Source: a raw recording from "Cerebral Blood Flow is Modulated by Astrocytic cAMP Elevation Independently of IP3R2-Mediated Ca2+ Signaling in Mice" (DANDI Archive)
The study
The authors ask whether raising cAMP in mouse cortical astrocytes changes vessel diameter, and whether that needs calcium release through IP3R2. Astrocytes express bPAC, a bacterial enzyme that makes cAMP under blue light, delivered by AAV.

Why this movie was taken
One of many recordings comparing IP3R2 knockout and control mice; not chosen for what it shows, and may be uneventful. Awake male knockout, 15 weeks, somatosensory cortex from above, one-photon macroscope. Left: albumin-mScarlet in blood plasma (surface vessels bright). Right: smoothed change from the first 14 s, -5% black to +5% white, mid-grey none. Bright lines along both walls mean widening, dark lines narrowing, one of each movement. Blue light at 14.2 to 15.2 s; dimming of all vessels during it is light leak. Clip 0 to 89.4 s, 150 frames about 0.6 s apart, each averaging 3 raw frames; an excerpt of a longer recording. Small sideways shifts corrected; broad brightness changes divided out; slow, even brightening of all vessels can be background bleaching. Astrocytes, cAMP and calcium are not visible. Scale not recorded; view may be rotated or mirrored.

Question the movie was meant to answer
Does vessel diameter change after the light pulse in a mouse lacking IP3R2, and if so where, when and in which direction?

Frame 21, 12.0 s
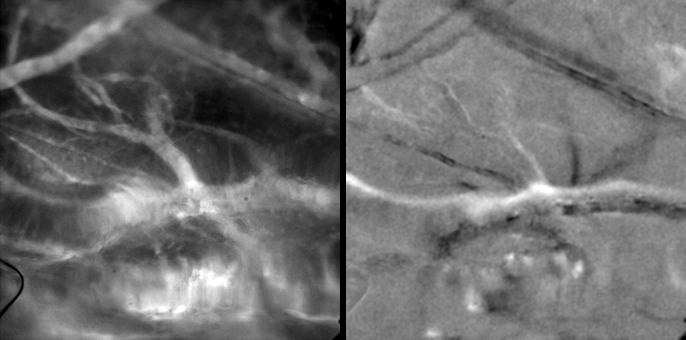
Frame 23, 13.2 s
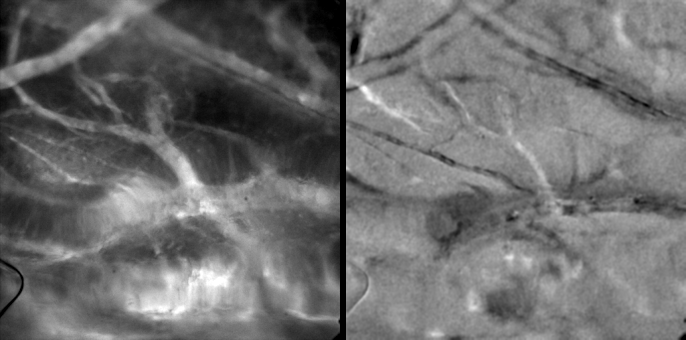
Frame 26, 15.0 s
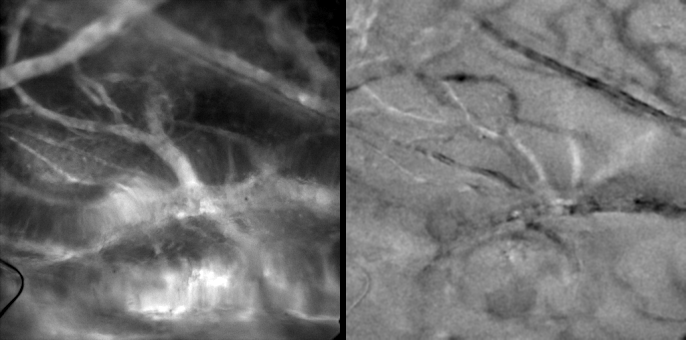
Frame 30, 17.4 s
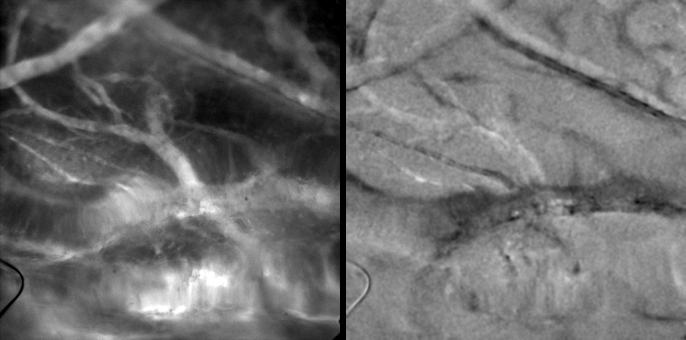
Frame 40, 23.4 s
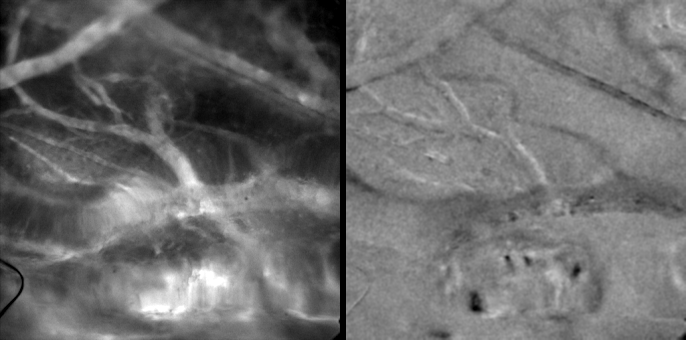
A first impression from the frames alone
Recurring bright plasma streams enter the trunk from one end, stay on one margin and pass within about two seconds. In the frames, the trunk's far left end brightens first and a narrow band then fills the tributary-side margin (11.4 to 12.0 s and 49.2 to 49.8 s), with weaker repeats near 54, 69, 73 and 89 s. No lasting widening follows. The broad opposite vessel often brightens in the same second, so two drainage paths appear to share a trigger. Red cells are dark in labelled plasma, so a brief fall in red-cell content from one feeding branch, carried without mixing, fits best (inference). The background describes only calibre changes, and this kind of signal could be mistaken for dilation in a difference image. One surge precedes the light, so bPAC is not needed.

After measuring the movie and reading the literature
Bright blood pulses stream along one vein margin
In one awake mouse, short pulses of brighter, possibly red-cell-poor blood repeatedly left a side branch and ran along one edge of a large surface vein, without the branch getting measurably wider.

What cannot be tested comes first: this movie has no measure of red cells, oxygen or behaviour, and its 0.6 s frames allow no real speed. Cause and trigger are therefore inference, and everything secure comes from one vein in one mouse.

A thin branch at the left brightens abruptly, and a bright band then runs along the same side of the trunk it joins. Frames 21 and 84 reach about nine times the band's noise. I then counted every branch peak of at least 0.8%. In 11 of 12 the far trunk peaks later, though three lags are close to zero; in 10 of 12 the branch gains contrast without becoming wider. Dips occur as well, so the signal moves both ways.

In the five main surges contrast rises by 17-57% while width falls slightly; a dilating arteriole, as control, widens by 2-3 px. A simulated dilation of the same strength should widen the branch to 14-17 px, except under heavy blur, when width is uninformative. Residual motion and focus are ordinary. Frame averaging and broad-brightness division could soften timing or deepen the opposite lane's dimming, but would not make an ordered delay along one vessel.

Evidence against a clean picture: a path 45 px away, over other vessels, also shows a positive lag, while two paths on the other side do not; in at least two weaker surges the far lane brightens too. The shared trigger with the broad vessel holds only late (r 0.80), not in frames 31-78, and is reversed in the first 30.

Red cells are dark in labelled plasma, so a brief fall in red-cell fraction fits best, at about 55%. Better oxygenation is the main rival: the first surge follows arteriole dilation, but the measured arteriole is not wider before the other four. A change in flow ratio or red-cell packing is also open.

Repetition is limited. In 0 of 5 other movies was a one-margin stream shown. One, the same mouse's other field, has pulsed brightening without widening; another knockout is suggestive only; the wild type mostly brightens with widening. Nothing links this to genotype or bPAC, and one strong surge precedes the light.

The source paper was not available. The nearest opened result is an early haemoglobin fall in draining veins at locomotion onset. What remains new is the origin in one branch, the ordered transit and the lane. Unmixed venous lanes are textbook; I did not find the pulses in print within a small search.

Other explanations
1. Oxygenation: better-oxygenated blood absorbs less. For: the first surge follows arteriole dilation by about 4 s. Against: the measured arteriole is not wider before f84, 91, 116 or 122 (18.1-18.9 px), though other arterioles were not measured; contrast gains of 17-57% look large for saturation alone (inference); a sister paper's filters are 560/40 and 630/75. About 20%.
2. Flow-speed effect on red-cell packing or scatter, or a changed flow ratio moving the boundary between two lanes of fixed brightness. For: opposite changes in the far lane at f21 and f84. Against: the feeder itself brightens, and the signal arrives later downstream. About 12%.
3. Calibre change. Against: width falls as contrast rises; simulated dilation should widen it unless blur is about 5 px. Heavy blur through thinned skull is not excluded. About 8%.
4. Motion, focus or processing. Against; ordered path. About 5%.
5. bPAC. One strong surge precedes the pulse (f21), most come much later; earlier pulses in the longer recording are not excluded.
Processing: averaging 3 raw frames smooths pulses and limits timing to under one frame but cannot make an ordered delay along one path. Shift correction could hide a movement trigger. Division by broad brightness could deepen faint opposite-lane dimming but not make a thin bright band. The excerpt limits claims about frequency and trigger.

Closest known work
Nearest: PMC11931294, opened, Eyre et al. 2025: locomotion in awake mice causes an early fall of total haemoglobin in large draining veins. Same: brief haemoglobin-poor signal in surface veins. Left as new: origin in one tributary, ordered transit, a separate lane, and no widening of the feeder; theirs is a regional average at about 75 micrometres, with compression suggested.
PMC6750893, opened: red-cell partitioning makes capillary haematocrit uneven and flow fluctuate; capillaries, no venous pulses.
PMC9191662, opened: cortical venule velocity profiles; no such pulses in the passages returned.
PMC10944460, opened: parallel venous streams there are separate vessels.
PMC9606131, opened: the plasma label; red cells dark; no venous pulses in the passages returned.
PMC10487464, opened: sister study, same label, diameters.
PMC11177117, opened: haemoglobin absorption alters widefield fluorescence, the basis of rival 1.
Unmixed streaming at vein junctions is textbook knowledge, not checked here.

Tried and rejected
Motion or focus: no change at surges. Arteriole dilation as common cause: holds for f21 only among five main surges. One shared trigger for trunk and broad vessel: only in f88-150. Parallel-path null: paths at -30 and -22 px show no positive lag (r at most 0.10), but the path at +45 px does (0.57), so it is a mixed control. Ridge path in 415 failed, replaced by regions. No lag along the trunk of 394, so transit was not shown there. ICA used only to find vessels. Not possible: raw-rate kymographs, red-cell label, oxygen, behaviour.

